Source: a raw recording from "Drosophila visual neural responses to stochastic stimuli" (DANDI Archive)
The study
The authors image neurons of the motion-detection circuit in the optic lobe of living fruit flies viewing visual stimuli. They alter ion channel expression in single cell types to ask how input timing sets the speed tuning of motion detection. Mi1 is one of the excitatory inputs to the direction-selective T4 (light-edge) cells.

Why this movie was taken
It is one of many recordings, from control flies and flies with altered channels, made to measure the response dynamics of individual cell types; it was not chosen for what it shows and may be uneventful. This female expresses the bacterial sodium channel NaChBac in Mi1. One panel shows two-photon fluorescence (930 nm excitation) of GCaMP6f in Mi1, brighter as calcium rises. The clip is a late excerpt (raw frames 9775-10554 of 11577), 0 to 59.69 s, 195 frames, 4 raw frames averaged in each, about 0.31 s apart. Times assume 13 Hz; the series header says 3 Hz, taken to be an error. The stimulus and its timing are not stored. Stripes or uniform flicker are probably stray stimulus light. Frames appear already motion-corrected, so black margins and jumps can occur. Light smoothing, fixed contrast, no bleaching correction; scale not recorded; orientation may be rotated or mirrored.

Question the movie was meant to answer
How does calcium in NaChBac-expressing Mi1 neurons vary over time and place during a visual stimulus session?

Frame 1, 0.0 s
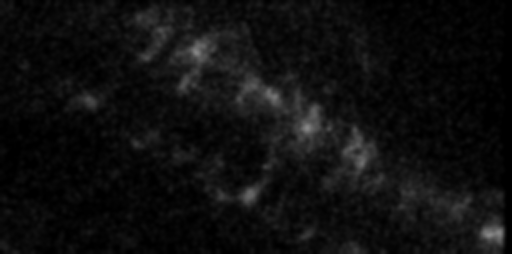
Mi1 neurons repeat once per column across the medulla, so each samples roughly one point in visual space. From earlier work, each has a cell body in the medulla cortex and a neurite that arborizes mainly in layers M1, M5 and M9-10. L1 releases glutamate in the dark, which inhibits Mi1 through chloride channels. Brightening reduces that release, so Mi1 depolarizes, calcium enters, and its terminals release acetylcholine onto T4 dendrites in M10. T4 compares this input with differently timed ones, so Mi1 kinetics can influence speed tuning. NaChBac, a slowly inactivating voltage-gated sodium channel, could amplify or prolong Mi1's depolarization; how it does so here is what the recording can probe.

At this moment GCaMP6f marks a chain of separate, tufted clusters running obliquely across the neuropil, probably the arbors of neighbouring columns within one layer. Thin processes leave some of them, and sparser patches alongside the chain may be other Mi1 layers or neurites crossing the plane. Most arbors are dim, and a few, including one at the far end of the chain, are brighter. That patchiness could reflect calcium, but also expression level or depth in the focal plane, so one frame gives no baseline and cannot show whether any column is responding.

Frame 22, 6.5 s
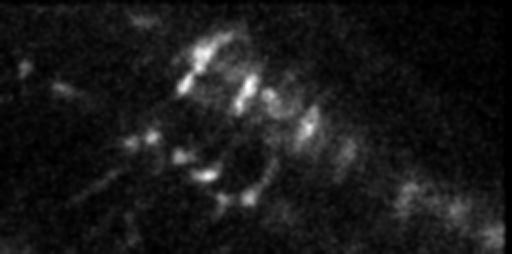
Individual Mi1 neurons now switch between low and high calcium within about a second, and neighbouring columns do so in different combinations. The whole array falls nearly silent by 3.1 s. At 4.3 s a few discrete arbors light strongly; by 5.5 s one of these columns is dim again while its neighbour is bright; at 6.5 s several columns are active together. Arbors that dim and return in place make calcium, rather than expression level, the likelier cause of much of the patchiness.

Thin neurites at 4.3 and 5.5 s join bright chain arbors to bright arbors in a second row, so calcium probably rises at two layers of one cell, as expected if depolarization spreads along the neurite. Which layers these are remains unclear.

A spatially patterned stimulus could release different columns from L1's inhibition, and the shared dip could be common darkening. NaChBac could instead be driving intrinsic, all-or-none-like events. Without stimulus timing, these cannot be separated, and axial brain motion may contribute.

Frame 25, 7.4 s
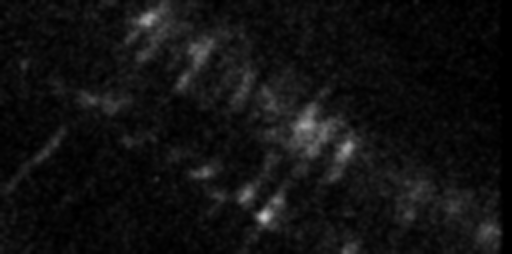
Individual Mi1 columns are now going through calcium transients that start quickly and decay more slowly, each on its own schedule. The two mid-chain columns that were bright at 6.5 s fade in place, one mostly gone by 7.1 s and the other still faint at 7.4 s. The column at one end of the chain is nearly dark at 6.5 s, bright by 6.8 s and then dims. At 7.4 s another column farther along the chain lights up together with a second-row arbor, whose neurite points toward it. This paired rise again suggests one cell filling with calcium at two layers.

The rises fit within a frame or two, so calcium entry is brief; the slower decay probably combines calcium clearance, GCaMP6f unbinding and any prolonged depolarization through NaChBac.

Arbors keep their outlines while neighbours change oppositely, which makes uniform axial motion a weaker explanation. The staggered onsets argue against uniform flicker driving this interval, but local stimulus changes and intrinsic events both remain possible.

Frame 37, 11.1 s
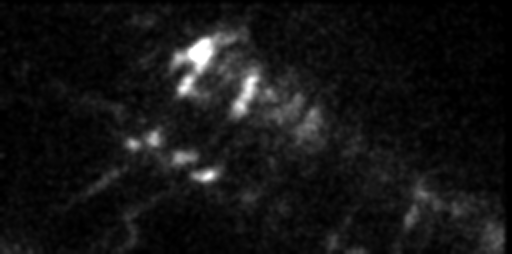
Single Mi1 neurons now show repeated calcium transients, and the same cell can be followed from one to the next. One chain column is bright at 8.0 s, dim at 8.6 s, bright at 9.8 s, nearly dark at 10.5 s and bright again by 11.1 s; a second-row arbor follows it each time, firmly pairing those two arbors. Its neighbour peaks separately at 8.6 s, fades strongly by 9.2 s and returns at 11.1 s after the array has gone almost quiet. The two coincide only at the last event, so they are not tightly coupled.

Signal also fills neurites beyond the second row. The second row may therefore be M5, with these neurites heading toward the next layer. One second-row arbor is bright at 11.1 s while the compact column above it is dim. A branching deep neurite brightens with that arbor, as it did at 4.3 s, so this is probably another cell whose chain arbor lies mostly outside the plane, rather than one layer acting alone.

Decay within about 0.6 s rules out seconds-long calcium plateaus here. Regenerative NaChBac events, probably ended by inactivation and potassium currents, would fit, but so would a changing local stimulus.

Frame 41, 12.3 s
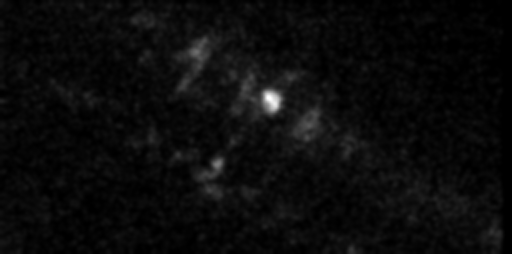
Mi1 columns that were active together at 11.1 s now run down in parallel, while a single neighbour fires alone. The two bright chain columns, the second-row arbors and the neurites beyond them are still visible at 11.4 s, weaken clearly by 11.7 s and are faint by 12.3 s. This similar time course suggests a shared end to their drive, perhaps local darkening renewing L1's inhibition, followed by calcium clearance and GCaMP6f unbinding. The decay takes about a second, longer than the 0.6 s noted earlier, but still no sustained plateau.

Against this decline, the next chain column, dim at 11.4 s, rises by 11.7 s, is intense at 12.0 s and stays so at 12.3 s. A small second-row spot brightens with it, and a faint neurite at 12.0 s points from that spot toward the column, so they are probably one cell. The spot seems to dim first, but the column's centre is at the display ceiling, so that order is uncertain.

An isolated onset during neighbours' decay argues against uniform flicker; a local bright patch or an intrinsic NaChBac event would both fit.

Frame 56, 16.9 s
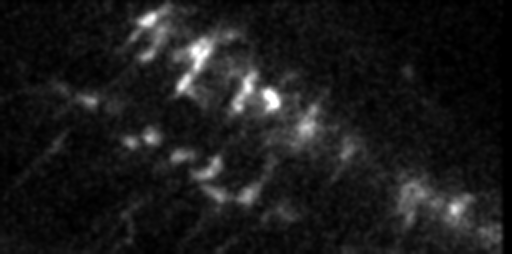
The Mi1 array passes from a relay of single-column events to a near-synchronous rise. The lone column of 12.3 s fades by 12.9 s as the next two columns along and several second-row arbors brighten. One of these columns is visibly joined by its neurite to a second-row arbor at 13.8 s, and both stay raised at 12.9, 13.8 and, more weakly, 14.8 s. That could be prolonged depolarization through NaChBac or repeated events, so the earlier case against seconds-long elevation is weaker for this cell.

Activity then reappears in an earlier column at 14.8 s and reaches the far end by 15.4-16.0 s, so there is no single wave. At 16.0 s mid-chain arbors dissolve into a diffuse band, perhaps out-of-plane cells or axial motion.

By 16.9 s most chain columns, second-row arbors and thin deeper neurites are bright together. Broad brightening that relieves L1's inhibition would explain this synchrony more simply than coincident intrinsic events, though a return of the focal plane may exaggerate it.

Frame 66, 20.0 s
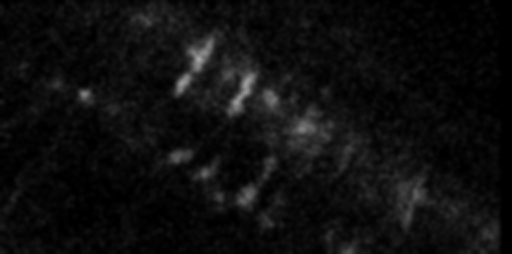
The shared Mi1 activation breaks apart column by column. By 17.5 s the two elongated mid-chain columns have lost most of their signal, while the compact column beside them stays bright; the rest of the array sags by 17.8 s without falling silent. One elongated column recovers at 18.2-18.5 s with columns at both ends of the chain. The compact column then peaks at 18.8-19.1 s as that neighbour dims, and by 20.0 s it has faded while both elongated columns are bright.

A small second-row spot rises and fades with the compact column, and another second-row arbor follows the recovering elongated column. The larger crescent-shaped arbor touching the spot is dim at 18.8 s and flares only at 19.1 s, so it belongs to a different cell. Calcium therefore seems to rise through each cell's layers together but separately between columns, as point-by-point visual drive would require.

Repeats about 1-2 s apart suggest NaChBac recovers quickly enough to contribute again, if these are regenerative events, though patterned light could pace them. In the other elongated column the outer tuft flares alone at 18.8 s, then a straight process fills along its full length by 19.4-19.7 s; these may be two overlapping cells.

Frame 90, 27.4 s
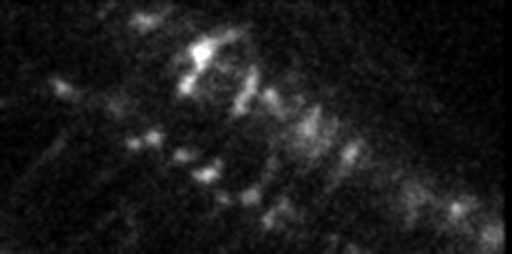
The Mi1 array drops into another quiet period and then recovers cell by cell. Most cells have dimmed by 21.2 s and the field is nearly dark by 21.8 s. One second-row arbor then fires almost alone at 22.5 s, with a thin deep neurite running from it away from the chain; a diffuse patch beside the compact column brightens faintly with it. By 23.7 s that arbor too is almost dark, so the calcium cleared within about a second.

This arbor is not the compact column's partner. At 25.8 s the compact column flares with a small second-row spot while the arbor stays dark; the arbor and its deep neurite follow only at 26.2 s. It is probably a separate cell whose chain arbor lies mostly out of the plane.

Recovery begins in the upper chain: at 24.0 s the branched upper column and a pair of second-row spots jump from dark to intense within one frame. Columns at both ends and mid-chain follow by 24.9-25.2 s, and by 27.4 s many columns are active together. This lull comes about 10 s after the quiet around 13-14 s and 20 s after the one at 3.1 s, which suggests a repeating shared drive, perhaps periodic darkening renewing L1's inhibition. Within it, single-cell events fit local light or NaChBac-boosted firing.

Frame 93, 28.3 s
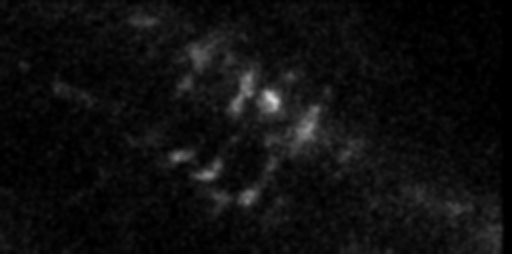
Most Mi1 neurons shed their shared calcium rise over about a second, while individual columns fire on their own schedules. The upper elongated column is intense at 27.4 s, clearly weaker by 27.7 s and faint by 28.3 s, and columns at both ends of the chain fade with it. The compact column does the opposite, jumping within one frame to a peak at 27.7-28.0 s and only beginning to decline at 28.3 s.

A small second-row spot brightens with the compact column at 27.7 s, and by 28.0 s a thin neurite runs from it toward that column, so they are probably one cell. The larger arbor touching the spot is already bright at 27.4 s and belongs to a different cell, shown by the deep neurite that fills with it. The elongated column beside the compact one sinks until 28.0 s, then partly returns at 28.3 s together with its own second-row arbor; two layers rising together make a new event likelier than sharper focus.

Broad darkening could restore L1's inhibition to most columns, but the compact column's late peak needs local light or a NaChBac-boosted event in that cell.

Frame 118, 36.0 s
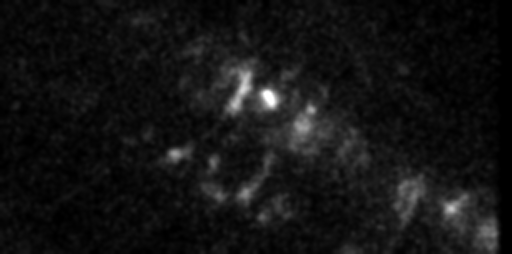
Mi1 neurons now alternate between near-silence and shared activity, recruiting a different set of columns each time. Many chain columns and second-row arbors are bright at 29.5 s. By 30.8 s the compact column has largely faded while the elongated column beside it peaks and a process beyond the chain's end lights intensely; lying parallel to the elongated columns, it is probably another column's arbor.

The array is almost dark at 32.0 s, as expected if broad darkening restores L1's inhibition. Yet between 32.6 and 32.9 s the upper branched column, the elongated column, the compact column and their second-row neighbours fire together at full strength, while most of the chain's far end stays dark. What is seen at 33.5 s is the decay of that event, and by 34.8 s every column is near its floor, with no cell holding its calcium. A subset of cells can therefore fire during a shared lull, through local light or NaChBac-driven events.

At 36.0 s the far end, the compact column and the elongated column beside it are bright while the upper end stays dim. The compact column's small second-row spot brightens with it; a thicker neurite links a different second-row arbor to the next column along.

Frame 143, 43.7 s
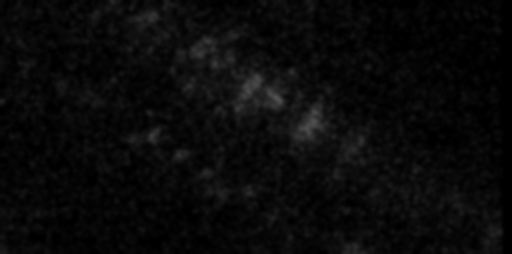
Neighbouring Mi1 neurons keep trading calcium events until the whole array goes quiet again. The compact column is intense at 36.0 s, gone at 37.2 s, intense at 38.2-38.5 s, weak at 40.0 and 41.2 s and intense at 42.5 s. The elongated column beside it is bright at 36.0 and 41.2 s, weak at 38.5 s and absent at 42.5 s. At 38.8 s most of the array rises together, but at 40.0 s the outer tuft of the upper branched column dominates instead. Side-by-side cells sampling adjacent points of patterned light could alternate like this, and so could independent NaChBac-boosted events.

At 42.5 s a thin neurite runs from a small second-row spot to the compact column, confirming that pair. The thicker neurite at 36.0 and 38.5 s joins another second-row arbor to the next column along, which is a different cell.

By 43.7 s all arbors are dim, including the compact column, so its calcium largely cleared within 1.2 s. This lull comes roughly 10 s after the previous one, so shared periodic darkening renewing L1's inhibition is the likelier cause, and no cell shows a lasting NaChBac plateau through it.

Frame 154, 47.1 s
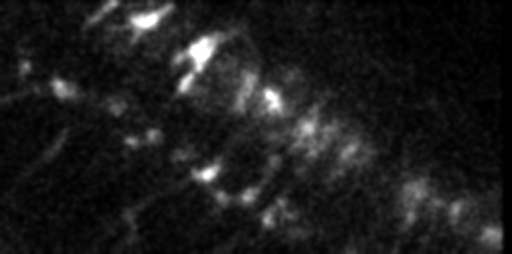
Single Mi1 neurons restart from the lull before the array turns on broadly again. By 44.3 s the branched column in the upper chain is intense, and the rod-like column beside it and one near the chain's far end are also bright. They weaken by 44.9 s, and at 45.2-45.5 s activity favours mid-chain columns and several second-row arbors. The branched column is intense again at 47.1 s, when columns along the whole chain, second-row arbors and deep neurites are active. Patterned light probably selects the first cells, and broader brightening relieves L1's inhibition at 47.1 s; NaChBac may sharpen either rise.

One second-row arbor is bright with the rod-like column at 44.3 and 46.5 s and weak as it dims at 47.1 s, so they are probably one cell. The neighbouring crescent-shaped arbor fills its branching deep neurite at 44.9 and 47.1 s. The small compact column is dark at the first of these and bright at 46.8 s, before the arbor rises, so the two are different cells that overlap only in the broad event. The crescent cell's own chain arbor probably lies largely out of the plane.

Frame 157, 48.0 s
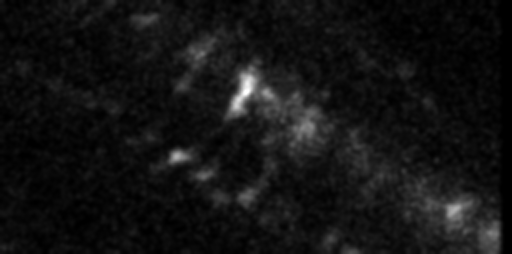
The broad Mi1 activation ends within about a second, while the rod-like cell starts a new event of its own. The branched column weakens step by step from 47.1 s to a faint trace at 48.0 s, and the deep neurites have faded from view by 47.7 s. Renewed L1 inhibition would explain so many columns decaying together, with no NaChBac plateau outlasting it.

The rod-like column dims further at 47.4 s, stops falling at 47.7 s and is intense at 48.0 s. Its second-row arbor also reappears at 47.7 s and brightens at 48.0 s, supporting their assignment to one cell, with calcium rising at both layers within the frame interval. The neighbouring crescent-shaped arbor and the small column beside the rod both decline, but so does most of the array, so this does not make them one cell.

Opposite changes in adjacent cells, matched across two layers in the rod-like cell, are hard to attribute to focal shift alone. A local bright patch or a NaChBac-boosted intrinsic event could trigger the rod's rise; a far-end column also brightens by 48.0 s.

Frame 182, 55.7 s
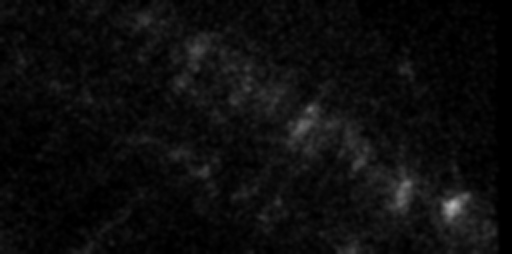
Mi1 neurons keep regrouping, so the same cell fires with different neighbours from one event to the next. The rod-like column, intense at 48.0 s, has lost its signal by 49.2 s. By 49.8 s it fires again with the compact column, the outer tuft of the branched column and several second-row arbors. At 50.5 s the straight part of the branched column is intense while the rod is weak, yet both are intense at 54.5 s. Such variable partnering argues against fixed coupling; changing patterned light or independent NaChBac-boosted events would fit.

Most arbors dim at 51.7 s, probably under renewed L1 inhibition. In this lull the branched column's outer tuft fires alone at 52.0-52.3 s with its inward segment dark, whereas at 54.5 s the straight process fills to the segment without the broad tuft. Two overlapping cells would explain this. At 53.2 s the compact column flares with a small second-row spot joined to it by a neurite, while the crescent-shaped arbor beside the spot stays dark; at 54.5 s that arbor fires with the compact column only moderately bright, so they are separate cells. The rod and its own second-row arbor are intense together at 54.5 s, supporting that assignment.

By 55.7 s the upper columns have largely cleared their calcium, without a lasting plateau, while a far-end column has brightened, so activity has moved to other cells.

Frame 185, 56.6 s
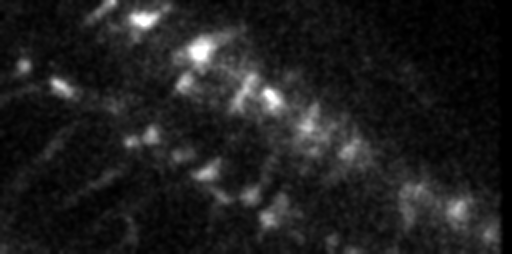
Mi1 neurons restart from the lull in sequence, and calcium entry spreads to most of the array within about a second. A mid-chain cell brightens modestly at 56.0 s. The rod-like and small columns are intense by 56.3 s, while the branched column and those beyond it stay dark. By 56.6 s those upper columns flare together with several second-row arbors and deep neurites, just as the rod is already declining. This order, loosely from the far end of the chain toward the upper end, would fit light advancing across neighbouring visual points and relieving each cell of L1's inhibition. One pass cannot exclude patchy light or NaChBac-boosted intrinsic events, and the far end stays active too.

The second-row arbor that rises with the rod at 56.3 s also fades with it, and a small spot rises with the compact column, supporting both pairings. The crescent-shaped arbor beside the spot is still dark at 56.3 s and flares with its deep neurite at 56.6 s, one frame after the small column, so it is a different cell. Some focal shift may contribute, but it would not easily explain such abrupt, cell-specific onsets.

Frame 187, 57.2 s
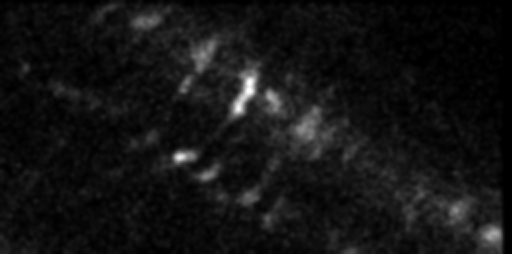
The rod-like Mi1 cell fires a second event while most of the array runs down. Its calcium falls through 56.9 s, then jumps within one frame to intense along its full length at 57.2 s. The second-row arbor paired with it flares at the same moment, and a thin neurite again runs from the rod's inner end toward that arbor, as it did at 4.3 s, so they are very probably one cell.

Only about 0.9 s separates this event from its peak at 56.3 s, so any NaChBac contribution must recover at least partly in that time. A single light edge sweeping the chain would not easily explain this repeat; patchy light or an intrinsic event would.

Meanwhile the upper columns, several second-row arbors and deep neurites fade, probably as L1's inhibition returns. The branched column and the segment inward of it decay together here. They have fired separately before, at 52.0 and 54.5 s, so they are probably two overlapping cells that were recruited by the same broad event. The last far-end column rises more gradually.

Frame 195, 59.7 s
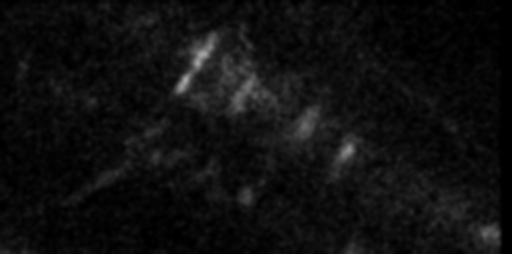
Neighbouring Mi1 cells keep firing separately through one more broad activation. After a brief decline at 57.5 s, much of the array rises together at 57.8 s. At 58.2 s the branched and small columns are intense while the rod and its second-row arbor have dimmed. Those two recover together by 58.5 s, and the rod peaks near 58.8 s with their joining neurite faintly filled. This third strong rise within 2.5 s suggests repeated patchy light or intrinsic events, with NaChBac recovering between them if it contributes. The crescent-shaped second-row arbor is also bright at 58.2 s, but overlap with the small column in so broad an event says little about whether they are one cell.

By 59.4 s the second row is nearly dark, probably under renewed L1 inhibition, while a straight upper process is intense and fades by 59.7 s. It includes the segment inward of the branched tuft, which stayed dark when the tuft fired at 58.2 s, so two cells overlap there. A deep neurite visible at 59.7 s roughly continues its path, though focal shift may be revealing it. No lasting plateau appears as the excerpt ends.

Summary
Mi1 neurons carry brightening signals, one column at a time, to T4 cells. From earlier work, light reduces L1's glutamate release and so relieves Mi1's inhibition. Mi1 then depolarizes and calcium enters; NaChBac should amplify or prolong this, and in fly Kenyon cells it produces depolarizations lasting over 100 ms [PMC12487611]. Here, calcium rose in discrete transients that usually started within one or two frames and decayed with time constants of about 0.4-1.5 s. Within an unclipped arbor, most events reached similar heights. A lone column fired at 12.0-12.3 s while its neighbours decayed. Many columns rose together near 16.9, 27.4, 47.1, 56.6 and 57.8 s, then separated again. Quiet periods recurred about every 10 s, near 3, 13, 23, 34, 43 and 53 s, and the columns shared the same phase of this cycle. Periodic darkening could explain it. Yet single cells or small groups fired within the quiet phases, as at 22.5, 32.9 and 52.0 s. The rod-like cell peaked three times between 56.3 and 58.8 s. Stereotyped, all-or-none-like events timed by shared and local drive fit NaChBac-boosted firing, but patterned light could contribute.

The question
The movie answers this partly. Calcium varies over about a second, largely cell by cell, on top of a shared cycle of about 10 s. The cycle is strongest toward the chain's far end; the branched column and the crescent-shaped second-row arbor follow it weakly. Five second-row arbors each track one chain column closely. No cell held a plateau through a lull; the slowest, a mid-chain cell, stayed raised at 12.9-13.8 s. In one control recording, Mi1 brightness varied gently, with bright and dim levels differing about 1.7-fold against about 6-fold here, and no abrupt flares. That contrast fits a NaChBac effect, but it is one fly with another imaged region and unknown stimulus. Response delay and tuning cannot be read without stimulus timing, and about 0.3 s sampling, clipping and focal shifts limit the kinetics.

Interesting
1. Adjacent cells fire independently and can repeat within about 0.6 s (rod-like cell, 28.6 and 29.2 s) with similar peak heights. I am confident of the independence, and moderately so that the events are regenerative; indicator saturation or uniform flashes could also equalize heights. Record in darkness and during known stimuli, with and without NaChBac, adding voltage imaging.

2. Calcium rises together in two layers of a presumed cell: the compact column with a small second-row spot, the rod with its own arbor. The crescent-shaped arbor that fired at 22.5 s, apparently alone, lights with a branching deep neurite and a faint chain patch, so it is probably a separate, partly out-of-plane cell rather than a layer acting alone. I am fairly sure of this. Label single cells sparsely and image all layers in a fast volume.

3. The array quietens about every 10 s. A periodic stimulus is likeliest, because a 10 s component also appears in the control's Mi1 signal and in stripes, probably stray stimulus light, in another recording. I am confident of the period, not of its source. Log light, behaviour and a structural marker together.

